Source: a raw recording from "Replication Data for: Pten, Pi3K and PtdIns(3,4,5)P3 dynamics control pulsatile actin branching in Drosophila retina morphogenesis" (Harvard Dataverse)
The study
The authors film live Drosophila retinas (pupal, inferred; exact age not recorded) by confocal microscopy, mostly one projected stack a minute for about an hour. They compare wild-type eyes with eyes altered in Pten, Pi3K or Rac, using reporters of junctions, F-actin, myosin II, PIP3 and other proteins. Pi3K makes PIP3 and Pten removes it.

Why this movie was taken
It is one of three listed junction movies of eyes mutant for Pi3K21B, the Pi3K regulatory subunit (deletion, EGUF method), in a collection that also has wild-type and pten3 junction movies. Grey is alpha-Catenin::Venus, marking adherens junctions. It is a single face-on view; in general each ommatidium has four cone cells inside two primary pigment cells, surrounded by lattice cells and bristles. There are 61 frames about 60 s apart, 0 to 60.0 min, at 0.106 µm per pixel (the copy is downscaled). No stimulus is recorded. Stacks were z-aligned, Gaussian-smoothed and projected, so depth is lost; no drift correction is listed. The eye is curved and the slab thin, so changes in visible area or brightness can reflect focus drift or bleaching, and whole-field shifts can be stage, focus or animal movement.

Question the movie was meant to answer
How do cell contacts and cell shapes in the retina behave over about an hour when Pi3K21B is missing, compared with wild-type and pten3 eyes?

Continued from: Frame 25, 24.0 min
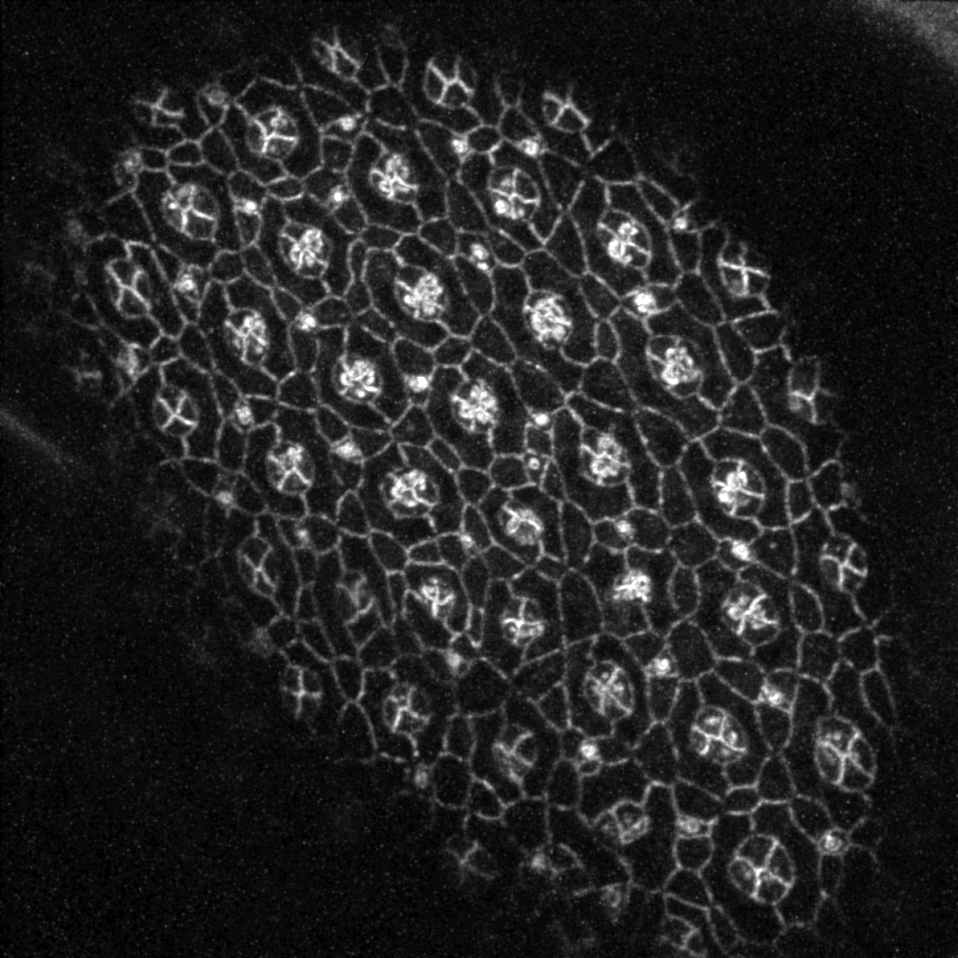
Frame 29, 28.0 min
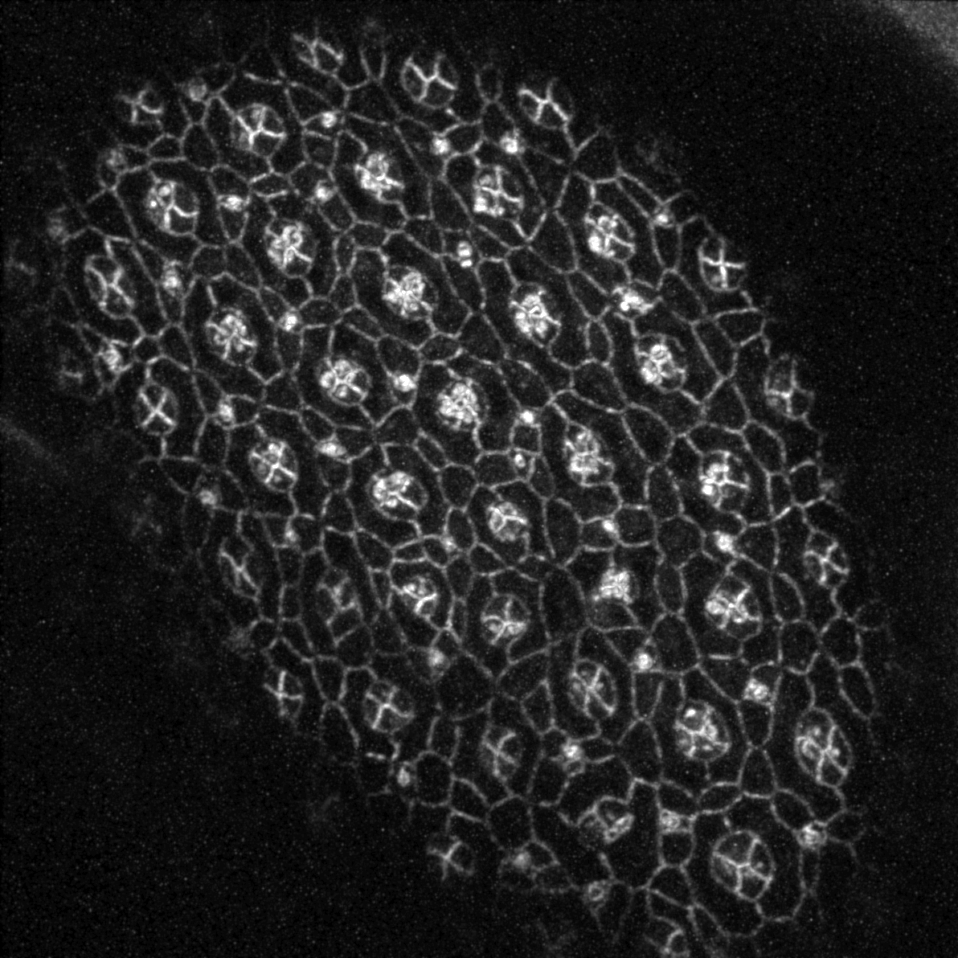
Several lattice cells enlarge in these four minutes without Pi3K21B, so contact expansion is not abolished here. The lens-shaped cell above the central quartet has regained about an eighth of its area since its 22 min low, only part of what it lost. A larger lattice cell beside the three-armed ommatidium, which had shrunk by more than a third from the start to about 20 min, grows again by almost a fifth. The slender cell above centre also broadens by about 15%. At its top, the former contact between a pigment cell and a lattice cell is gone, and the slender cell and the lattice cell above it meet, possibly across a very short new contact. That would be a neighbour exchange, though it is near the limit of resolution.

A bristle group near the upper centre keeps its two compact foci, probably junctions between its tightly packed cells. Several central quartets show plainer cone crosses with fewer photoreceptor-like rings, while cone outlines along the upper margin become more complete. A uniformly deeper slab would not give both, so the eye has probably tilted slightly as it drifted, mostly after 26 min. The three-armed cone junction persists.

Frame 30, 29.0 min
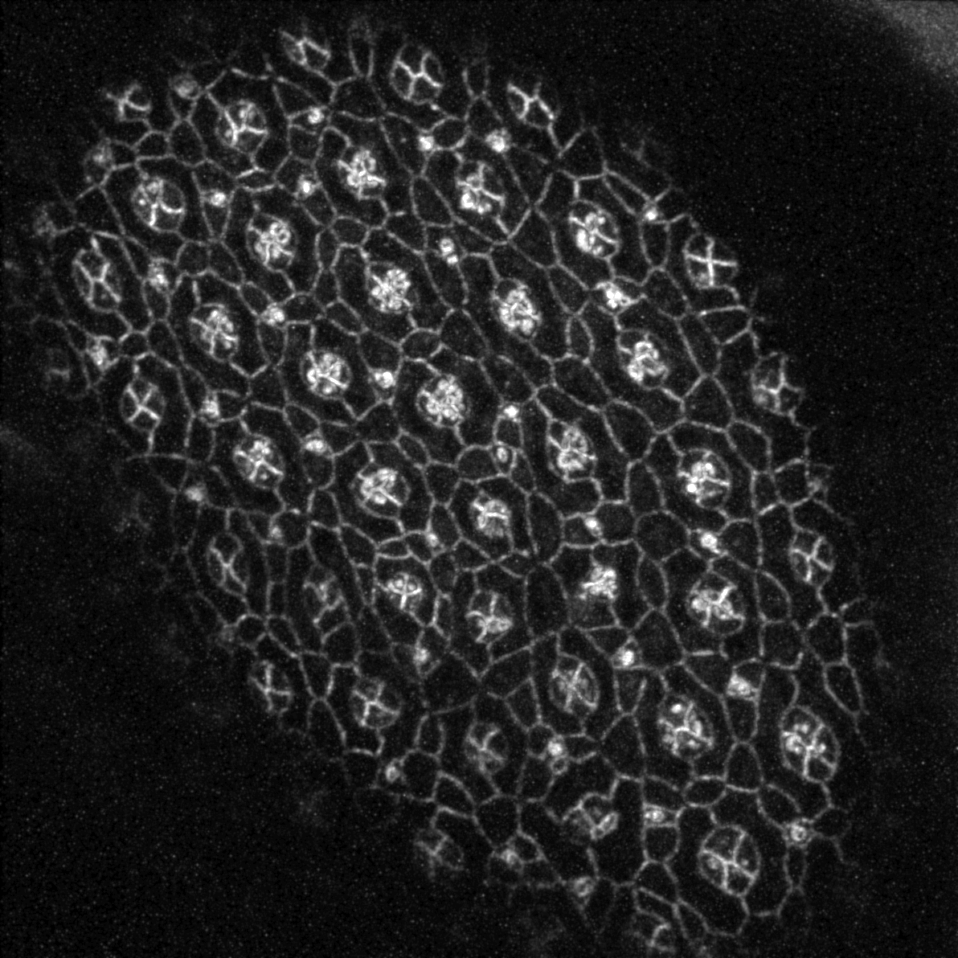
The eye moves as one sheet over this minute, without cells changing places. Cone quartets, pigment cells, lattice cells and bristle groups keep their neighbours, and I see no contact collapsing or detaching, so α-Catenin junctions still hold without Pi3K21B. The shared movement is nearly the same at the centre and the margins, and the small differences are no larger than in other intervals, so this minute does not show the domed eye rolling.

The lens-shaped lattice cell keeps the area it had regained by 28 min. The slender cell wedged between two ommatidia above centre also stays broader than it was at 24 min. One minute is too short to add to either change.

One bristle group's paired foci separate more clearly and another shows an open ring. These are probably the tightly packed junctions of bristle cells seen at a new angle, since the lattice contacts around them barely change.

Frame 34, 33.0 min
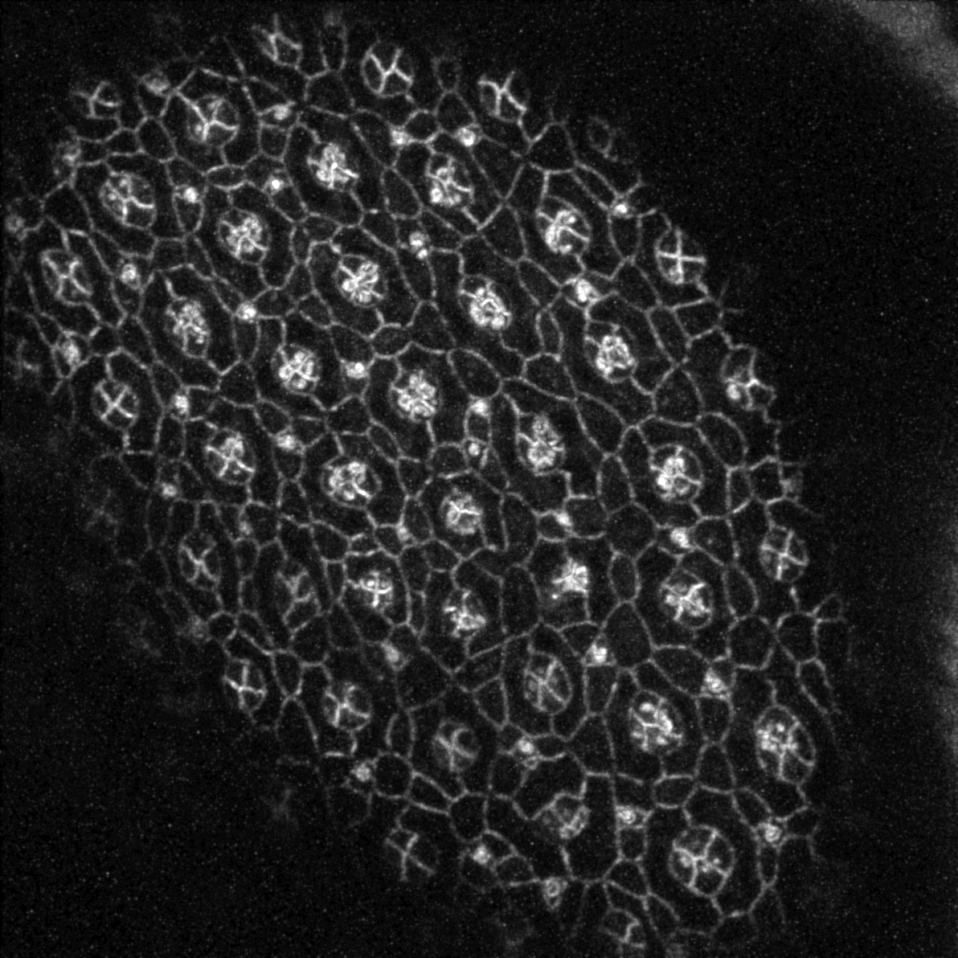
One small part of the lattice has probably changed neighbours without Pi3K21B. At the top of the slender cell above centre, the slender cell and the lattice cell above it now share a short, direct contact, while the pigment cell and lattice cell that touched there at the start are kept apart. The swap took roughly a quarter of an hour from the collapsed vertex and left no gap in the α-Catenin outline. A small tilt could still mislead at this size. Other contacts persist, with no detachment or cell loss.

The lens-shaped cell above the central quartet has slowly re-expanded, to almost a fifth above its 22 min low, so its narrowing does have a return phase, though a partial one. The lattice cell beside the three-armed ommatidium shrinks again by nearly a fifth after its growth by 28 min, so these changes are not in step.

Just above the paired bristle foci near the eye's centre, a lattice cell's faint, punctate border becomes nearly continuous and the cell looks like a fuller oval. α-Catenin may be filling in, or the border may have come into the imaged slab. The open ring in the lower focus compacts again, as expected from changing depth. The eye drifts almost uniformly, most between 32 and 33 min. The three-armed cone contact persists.

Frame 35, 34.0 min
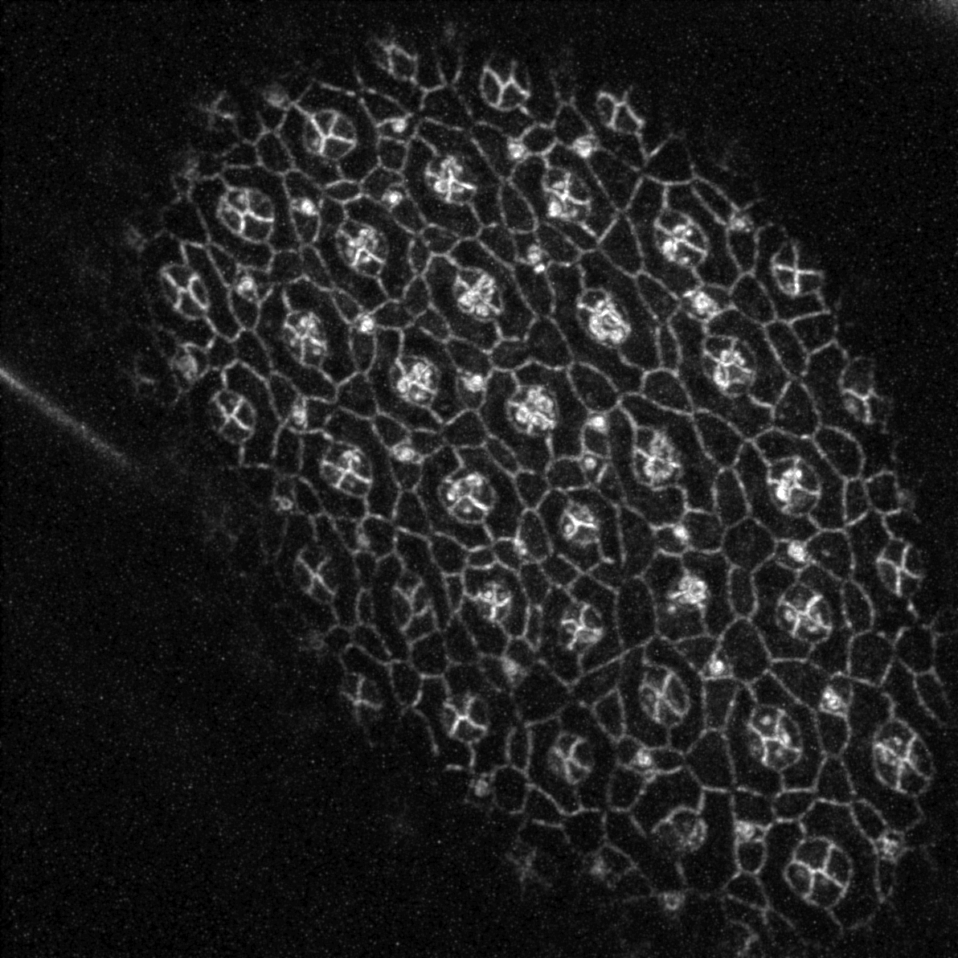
The retina is carried sideways as one rigid sheet by roughly an ommatidial width, while its cells stay where they are relative to each other. Cone quartets, bristle groups and lattice cells at the centre and margins travel almost the same distance, and tissue outside the eye moves too. This is another stage recentring or a shift of the whole animal, and it shows no rolling.

Several quartets, including the small ommatidium, now show barer cone contacts with fewer photoreceptor-like rings, while some marginal units fade. Shallower sampling of a domed eye predicts both, so photoreceptor junctions have probably not been lost. The three-armed contact is especially clear, again pointing to a missing cone cell.

The lattice keeps its contacts without Pi3K21B. The oval cell above the paired bristle foci retains its continuous α-Catenin outline despite the depth change. The lens-shaped cell keeps its regained area and the slender cell above centre is unchanged, so their sizes do not simply follow depth.

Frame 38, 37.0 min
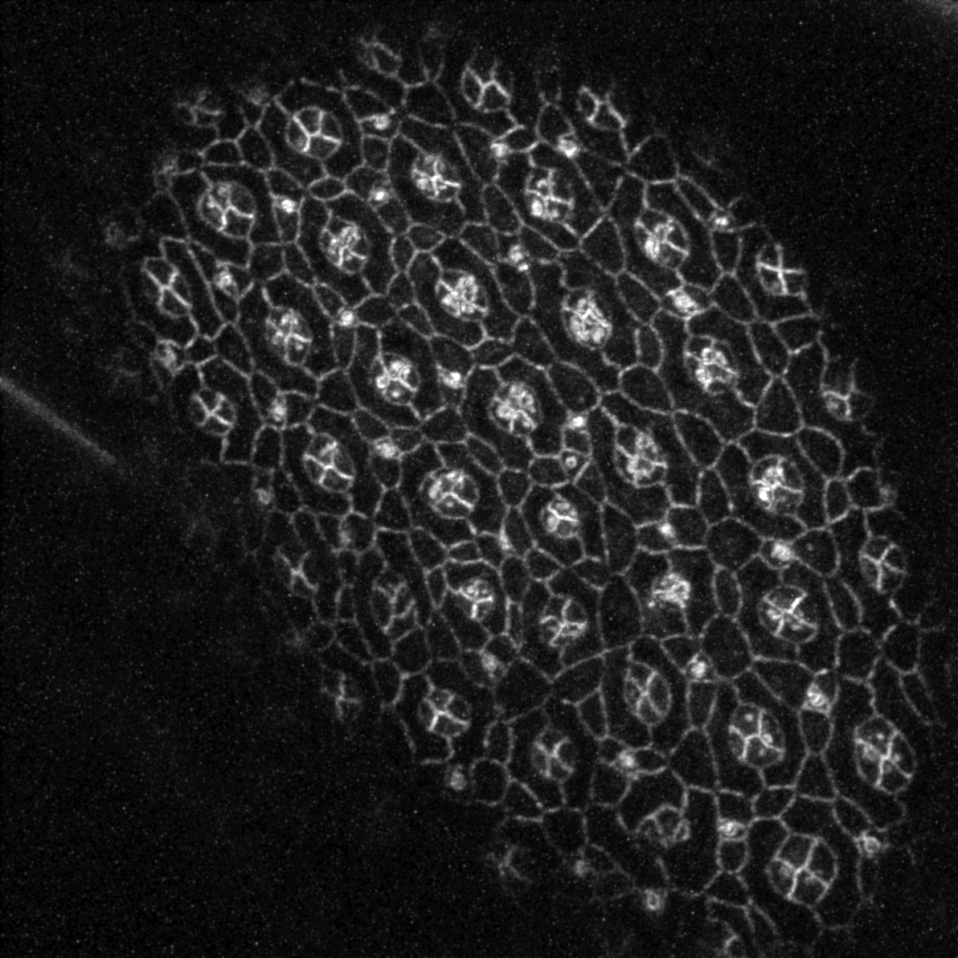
The lens-shaped lattice cell above the central quartet has begun to shrink a second time. Its area peaks near 34 min and is about 5% lower by 37 min, a small change that so far only hints at another contraction. Elsewhere the lattice cells keep their neighbours over these three minutes without Pi3K21B, and the short new contact at the top of the slender cell above centre holds. I see no α-Catenin contact detach.

The lower of the paired bristle foci reopens into a ring by 36–37 min, as it did at 29 min before compacting again. The same small junction loop is probably moving in and out of the imaged slab. Cone outlines become more complete in a lower-left marginal ommatidium while several upper-margin units fade, again fitting a slight tilt rather than local junction assembly and loss. Most of the shared drift comes between 36 and 37 min. The three-armed cone contact persists as rings beneath it become more visible.

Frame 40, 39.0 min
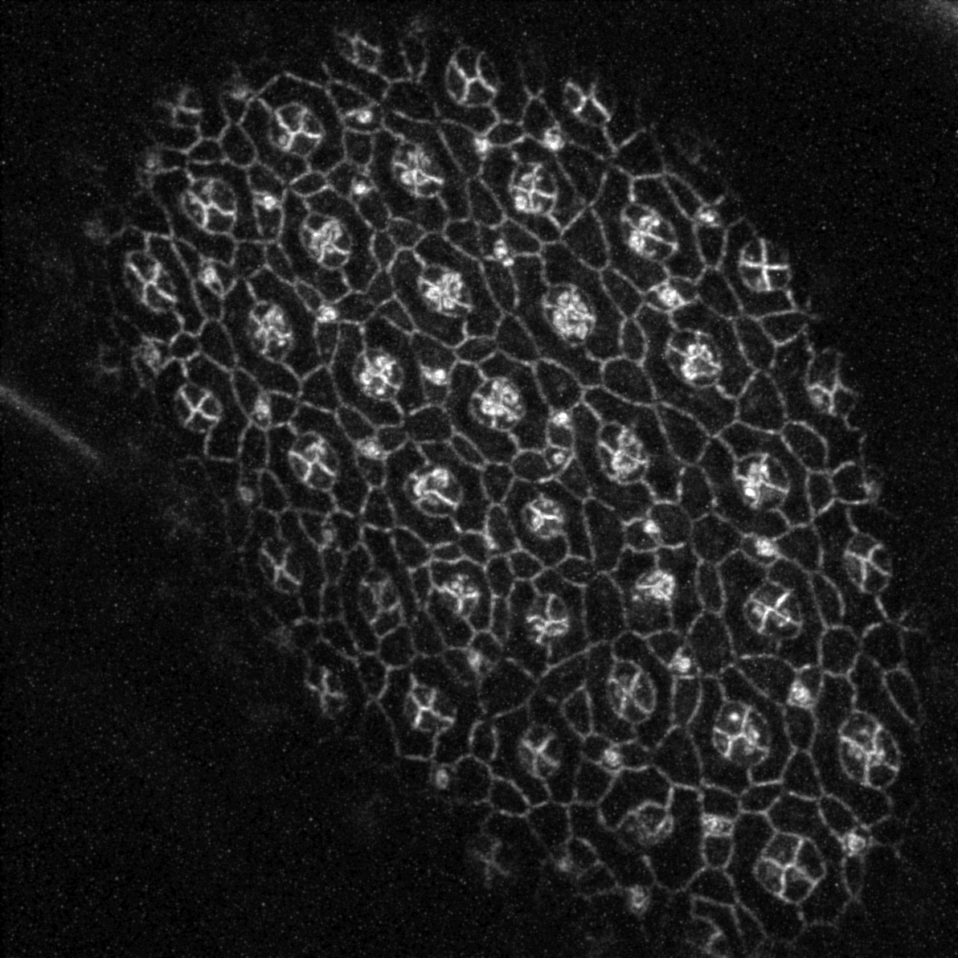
The lens-shaped cell above the central quartet keeps shrinking, now about a tenth below its size at 34 min. Expansion by 10 min, shrinkage by 22 min, partial re-expansion by 34 min and this renewed decline look like a slow, irregular cycle lasting tens of minutes, though depth could still contribute to the smaller steps. The lattice otherwise holds its α-Catenin contacts and neighbours without Pi3K21B, and I see no collapse or detachment over these two minutes. The oval cell above the paired bristle foci keeps its continuous outline.

In several upper-margin ommatidia that had faded by 37 min, the cone contacts now form fuller outlines, clearest at 39 min. The lower bristle focus stays a ring. Upper ommatidia also shift slightly farther than lower ones within the shared drift. Together the fuller outlines and uneven shift fit the domed eye tilting back through the imaged slab, so the earlier fading was probably not junction loss. The small ommatidium's three-armed cone contact persists.

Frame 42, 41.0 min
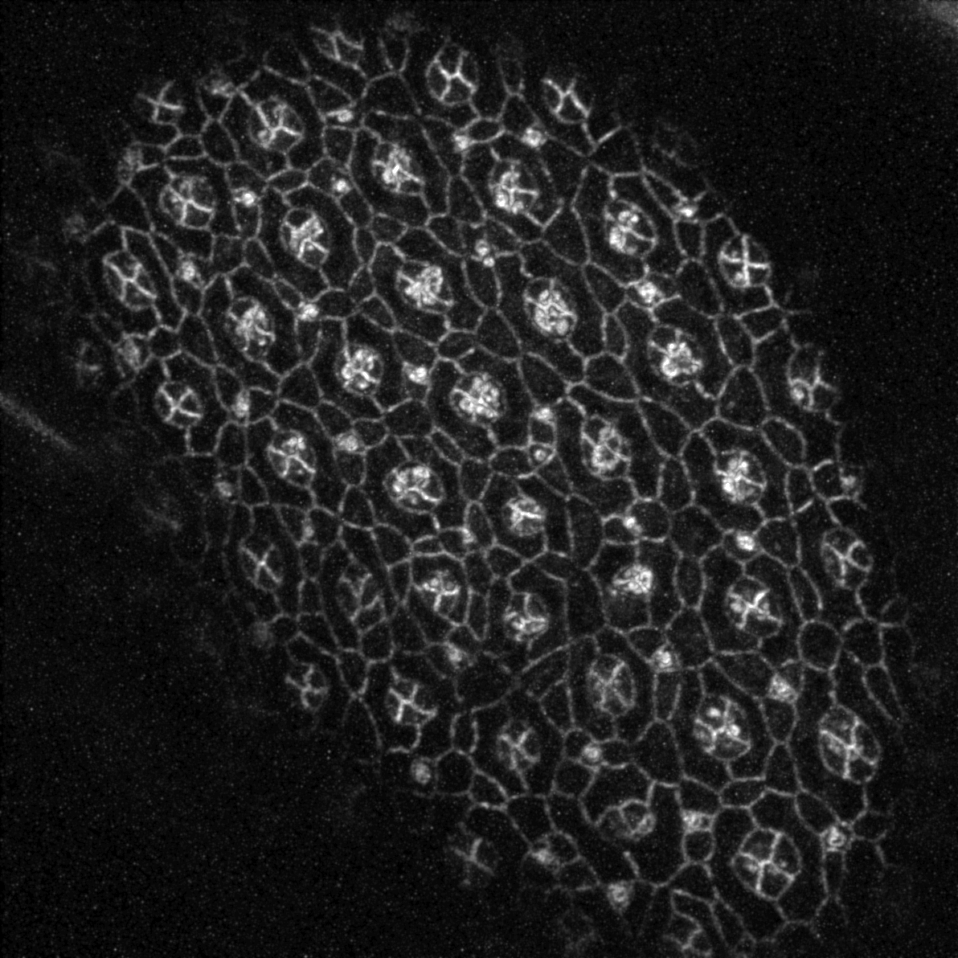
The lattice holds its α-Catenin contacts without Pi3K21B through 41 min, with no exchange, collapse or detachment in these two minutes. Nearly all the movement comes between 40 and 41 min, when cone quartets, bristle groups, lattice cells and tissue outside the eye shift sideways together, so the cells are being carried rather than rearranging. The lens-shaped cell above the central quartet stays small after its second decline, more than a tenth below its size at 34 min, while the slender cell above centre and the oval cell above the paired bristle foci barely change. Neighbouring lattice cells therefore remain in different phases.

Along the left and lower-left margins, several ommatidia reveal more complete cone contacts at 41 min, including one that was only a dim smudge at 39 min. The lower bristle focus stays an open ring. These fuller contacts accompany the shift, so the curved eye has probably been sampled a little deeper there, rather than several units assembling junctions at once. The small ommatidium keeps its three-armed contact, still consistent with a missing cone cell.

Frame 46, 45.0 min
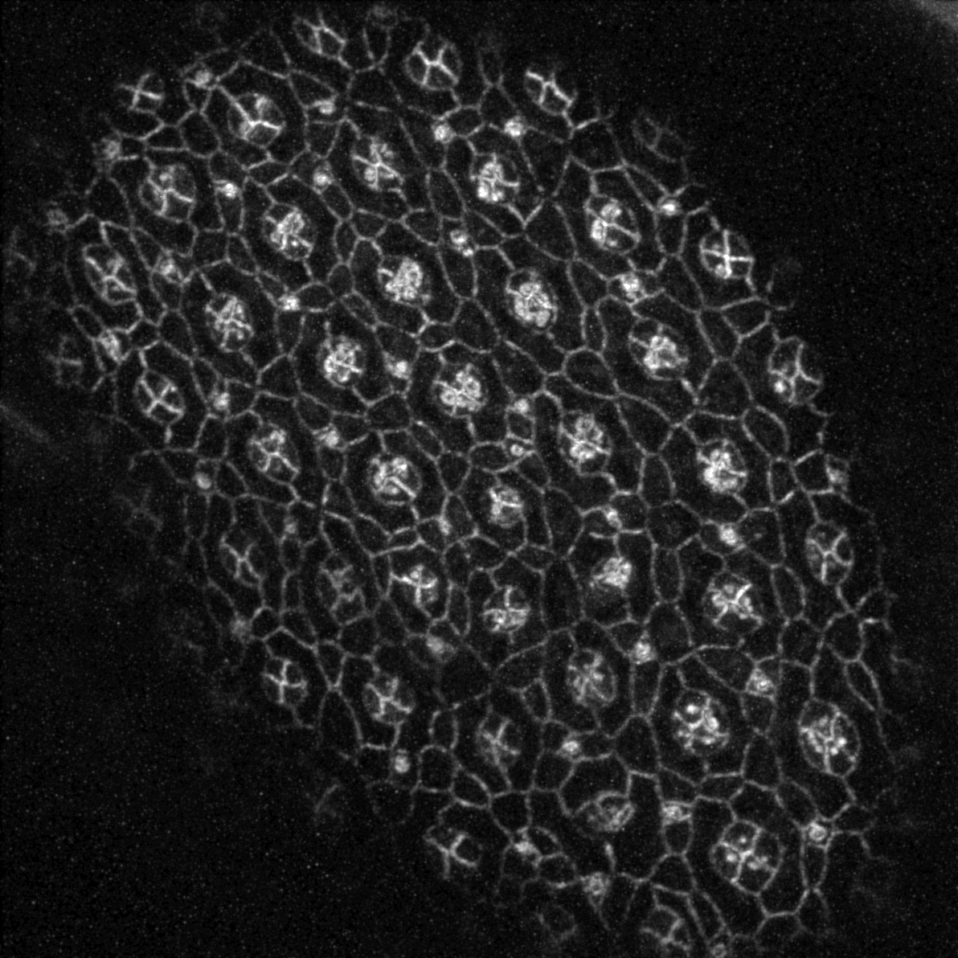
Single lattice cells keep changing size independently without Pi3K21B. The lens-shaped cell above the central quartet has shrunk to its 22 min low again, while the slender cell above centre broadens by about a tenth and the large oval lattice cell beside the three-armed ommatidium's right-hand bristle group shows no matching change. Opposite trends within one small area favour local contact dynamics over a common depth effect. Through these four minutes α-Catenin contacts link the same cells, with no exchange or detachment.

The eye drifts gradually and almost uniformly. More ommatidia emerge at the upper-right, left and lower-left margins, while the lowermost large quartet changes from a fairly bare cone cross to one with bright photoreceptor-like foci and rings. A compact bright spot also stands beside the cone junctions of a right-margin ommatidium. Sampling deeper into the domed eye would explain these together, without synchronous junction assembly. An upper-left quartet instead looks plainer, so the depth change is probably uneven. The small ommatidium's three-armed cone contact persists despite denser rings around it.

